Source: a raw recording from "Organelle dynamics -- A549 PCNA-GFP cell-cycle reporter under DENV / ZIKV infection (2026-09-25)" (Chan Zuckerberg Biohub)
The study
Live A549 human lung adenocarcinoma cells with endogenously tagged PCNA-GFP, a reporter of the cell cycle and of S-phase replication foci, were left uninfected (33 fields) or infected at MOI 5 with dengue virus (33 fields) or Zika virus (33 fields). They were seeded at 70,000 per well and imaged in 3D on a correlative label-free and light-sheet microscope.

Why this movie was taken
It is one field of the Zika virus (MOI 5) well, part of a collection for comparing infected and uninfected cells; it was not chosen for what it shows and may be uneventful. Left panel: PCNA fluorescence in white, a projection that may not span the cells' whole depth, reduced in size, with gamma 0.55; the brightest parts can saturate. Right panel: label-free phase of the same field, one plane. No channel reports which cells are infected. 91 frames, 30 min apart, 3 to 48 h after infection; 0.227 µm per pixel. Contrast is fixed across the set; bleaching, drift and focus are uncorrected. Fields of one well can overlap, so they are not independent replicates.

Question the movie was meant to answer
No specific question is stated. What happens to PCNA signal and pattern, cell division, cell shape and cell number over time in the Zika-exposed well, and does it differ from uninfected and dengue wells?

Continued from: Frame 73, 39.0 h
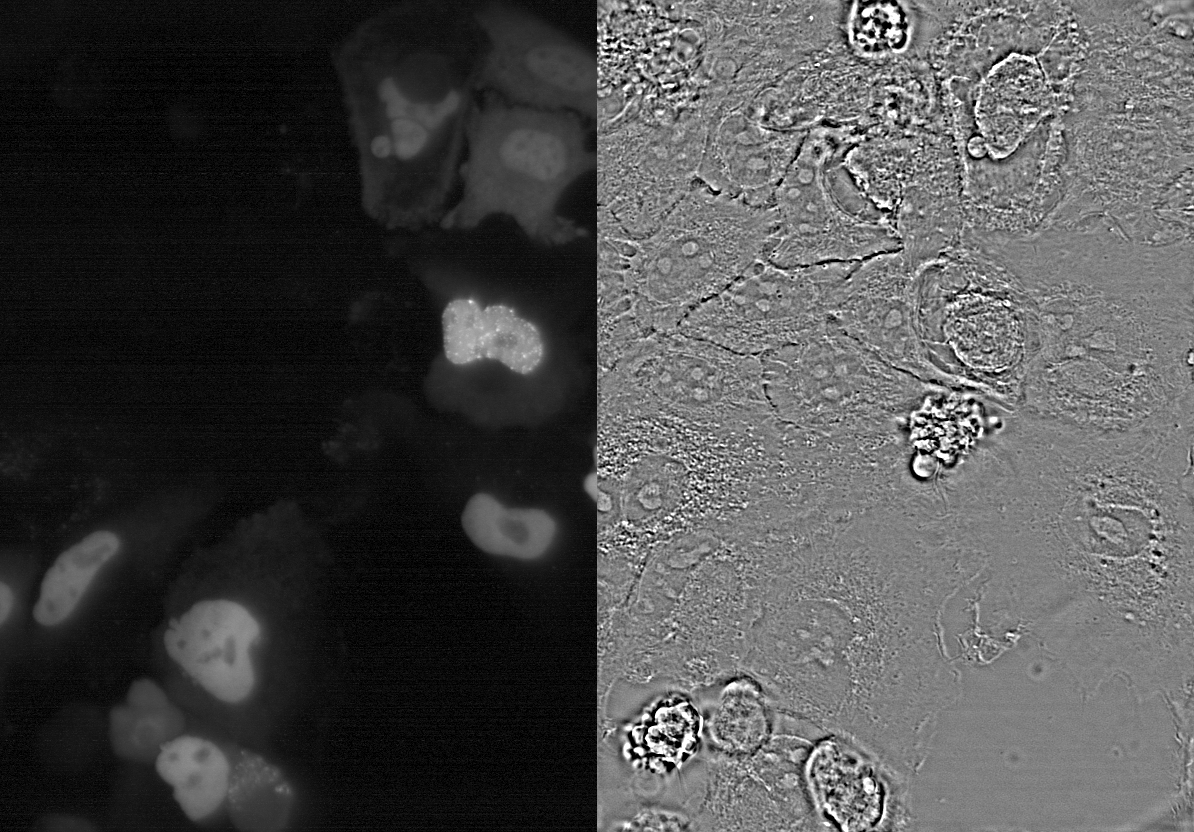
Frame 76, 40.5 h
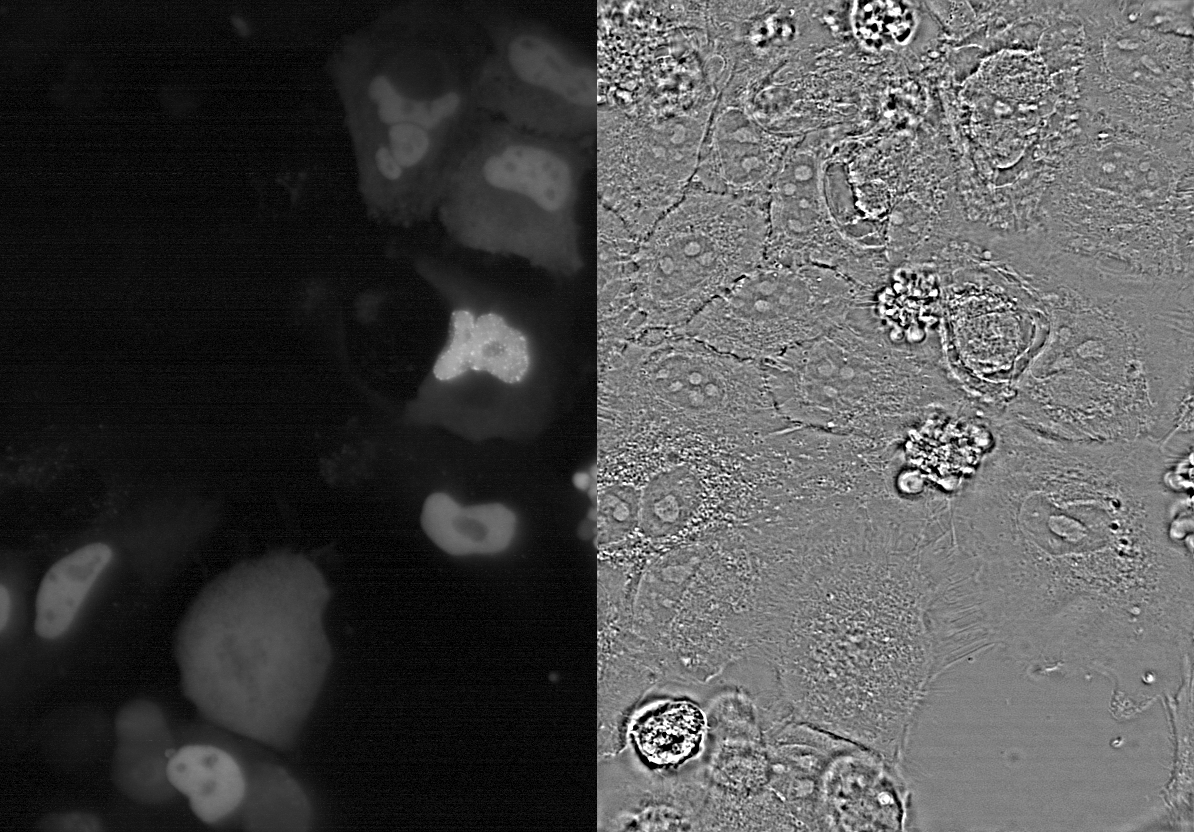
The lobed cell has gone from G2 into mitosis. Its nucleus stays bounded and smooth through 40 h, but by 40.5 h PCNA fills the whole cell as the nuclear envelope breaks down, with faint dark patches that are probably condensing chromosomes excluding it. Its margin is drawing back on retraction fibres but has not fully rounded. G2 lasted about 2 h, so even after a 25 h S phase the step from replication to mitosis is ordinary. The upper right daughters' nuclei also expand and gain contrast as import continues.

Death spreads alongside this. An untagged cell beside the granular one collapses into a blebbing cluster between 39 and 39.5 h. A tagged cell at the right edge, whose smooth, lobed PCNA bodies have sat there for hours without a visible division, breaks into bright round fragments by 40.5 h; both are probably apoptotic. In the lower cluster, the fragmented cell's PCNA specks even out, yet much signal remains, which weakens my suggestion of leaking membranes. The kidney-shaped nucleus still carries foci after 16.5 h. Infection remains unproven as the cause.

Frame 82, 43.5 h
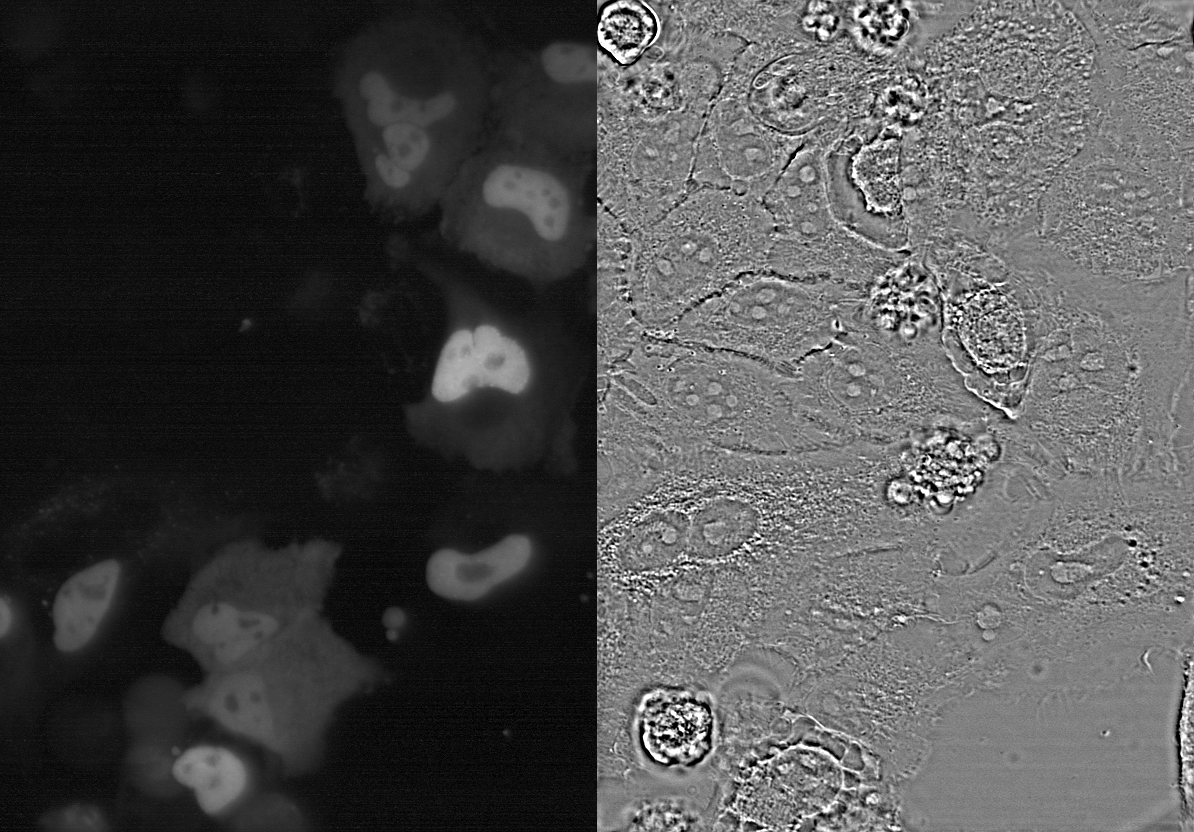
The kidney-shaped nucleus has finished replicating its DNA and probably entered G2. Its remaining small foci thin out from 41 h, only a few rim specks persist at 43 h, and PCNA is smooth by 43.5 h as the last clamps unload into the nucleoplasm. Its S phase lasted about 19 h, against about 13 h in its sister and 25.5 h in the lobed cell, so slow replication is not confined to the cell with an abnormal nucleus. Replication stress could explain it, and virus is not required.

The lobed cell divided quickly. At 41 h it is contracted on splayed retraction fibres, with faint dark bands that are probably chromosomes; by 41.5 h two daughters are spreading, and their nuclei gain PCNA contrast by 42 h. A tuft of fibre is left behind, severed, and rounds into PCNA-containing vesicles by 43 h, which are cytoplasmic debris, not a dying cell.

The apoptotic fragments at the right edge have gone by 41.5 h, probably detached. The granular cell narrows but still has not divided.

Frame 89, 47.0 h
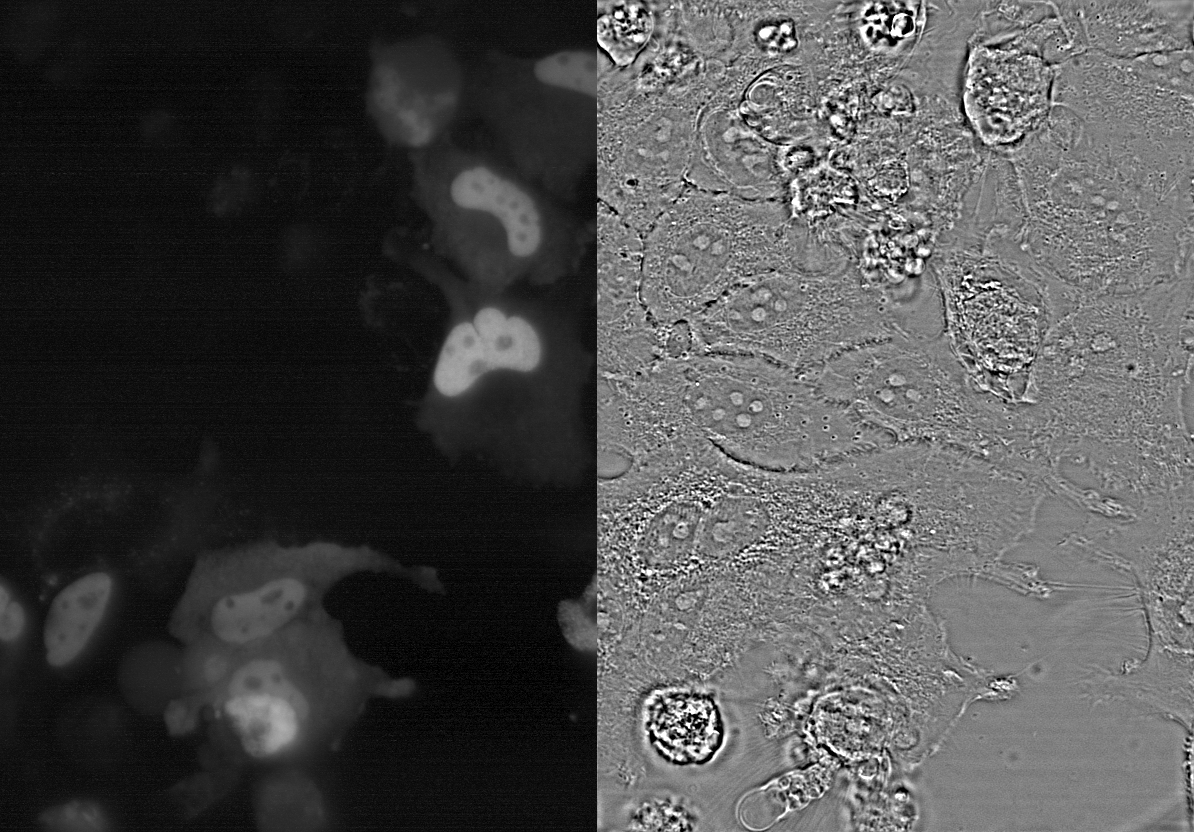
The field both starts a new round of replication and keeps losing cells. The elongated cell of the early frames, its nucleus now bean-shaped near the right edge, held smooth PCNA from 3 h to 43.5 h and filled with fine foci by 44 h, still present at 47 h. It has therefore probably entered S from a G1 or quiescent pause of at least 40 h, so its long silence was reversible rather than a G2 arrest. That cell draws away from its neighbours, while the upper daughter of the 41 h division stretches a thin tail along the widening gap.

The multinucleate cell stayed flat until 45.5 h, then by 46 h had contracted to a granular body on retraction fibres, its separate nuclei blurring. It has not divided by 47 h; collapse seems likelier than mitosis. An untagged neighbour becomes a blebbing cluster by 46 h, probably apoptotic. In the lower cluster, the last of the four daughters born at 10.5 h, smooth in probable G2 since 37 h, turns compact and patchy between 46.5 and 47 h as its cell shrinks and extrudes a large bleb, probably dying.

The kidney-shaped nucleus stays smooth, about 3.5 h into probable G2, slightly longer than most dividing cells here. Infection remains an unproven cause.

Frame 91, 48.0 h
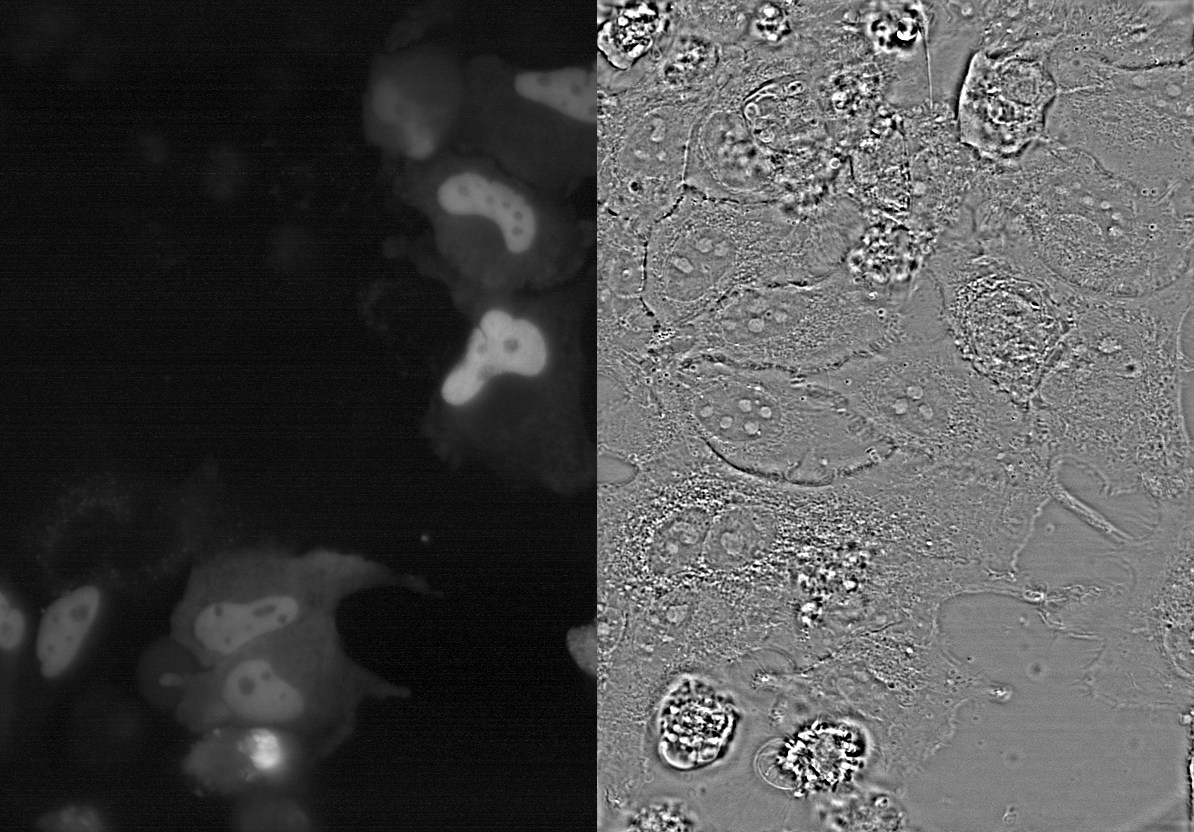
The dying cell in the lower cluster finishes its collapse, which makes apoptosis the best reading. Its patchy nucleus shrinks to a compact PCNA-bright mass by 47.5 h and a smaller, brighter knot by 48 h, as expected of pyknosis, while the body becomes a refractile ball with a clear, swollen bleb. With it, all four daughters born at 10.5 h have probably died without dividing again. The two 41 h daughters beside it stay spread, with smooth nuclei and dark nucleoli about 6.5 h into probable G1, so death is cell by cell rather than a failure of the whole sheet.

The kidney-shaped nucleus remains smooth 4.5 h after S phase, longer than in the cells that went on to divide here. One lobe narrows and elongates, but nothing indicates mitosis. The right-edge nucleus still looks textured, consistent with S phase. The multinucleate cell stays contracted, PCNA blurred, and undivided 2 h on, further favouring collapse over normal mitosis, although mitotic arrest is possible. The granular cell broadens again, so it remains alive or at least attached.

The field ends with cycling and death side by side; attributing the deaths to Zika needs the uninfected wells.

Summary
PCNA loads onto chromatin as replication foci in S phase, becomes diffuse in G2 and G1, and spreads through the cell when the nuclear envelope breaks down. These A549 cells cycled asynchronously. Two sister cells finished replicating by about 8.5 h, entered mitosis at 10 h and made four daughters at 10.5 h. Three of those re-entered S between 15 and 21 h. Other tagged cells divided at 15.5, 18.5, 25.5, 38.5 and 41–41.5 h, after 1.5–3.5 h in G2, and untagged neighbours divided too.

The 18 h division went wrong: its daughters rebuilt poor nuclei and apparently merged by 34.5 h. Probable apoptosis appeared at 26–27 h, in what was probably a nucleus still in S, and spread from 33.5 h. All four daughters born at 10.5 h probably died, one without replicating and three after 6 to 10 h in probable G2. The elongated cell stayed smooth for over 40 h, then entered S at 44 h.

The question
The movie answers this partly. PCNA kept passing through S-phase foci, clearance and mitotic dispersal (3, 14.5, 25.5 h), and cells still divided at 38.5–41.5 h, so exposure imposed no uniform cycle block. The covered area rose from about 67% early to 88% by 27–33 h, then stalled as cells rounded and blebbed (39, 48 h); three uninfected fields kept filling, to 92–100%.

Death differs from those fields: at 47.5 h about eight refractile, broken-up bodies lie here and at least five in a second Zika field, about four in one dengue field, and none or one in each uninfected field. A549 cells are reported to undergo apoptosis 48 h after high-MOI Zika infection (PMC7349056). These are a few fields from one well per condition, with different densities and no infection marker, so a viral cause is likely for the excess but not shown for any cell.

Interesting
1. Prolonged S phase. The lobed nucleus replicated from 13 to 38.5 h, then divided; the kidney-shaped one took about 19 h, and a third had replicated for at least 20 h before it probably died. Others took 10–16 h, and nine nuclei in the uninfected fields about 12–17 h, one lobed or binucleate cell there taking only about 13 h. Replication stress is plausible. Confidence is moderate: the durations are tracked, the cause is not. EdU pulses, γH2AX and infection staining would test it.

2. Death from G2. Three of the four daughters stayed smooth for 6 to 10 h after S and died, whereas dividing cells in this field spent 1.5–3.5 h there and those timed in the uninfected fields about 2–4 h. A G2 delay before death is likely, but all are close relatives, so inheritance or shared damage could explain it. Long smooth pauses and lobed or multiple nuclei also occur in uninfected fields, so neither the elongated cell nor the failed 18 h division is a sign of infection by itself.

3. Granular zones cupped by crescent nuclei, from 24 h, one of them breaking up at 34 h. I saw none like them in the uninfected frames checked, where a round ring was smooth and held a nucleolus. In Vero cells Zika forms perinuclear replication factories while dengue spreads more evenly (PMC5915449), but vacuoles or one cell inside another fit too. Staining for ER, dsRNA, Zika envelope protein and membrane, or electron microscopy, would tell.

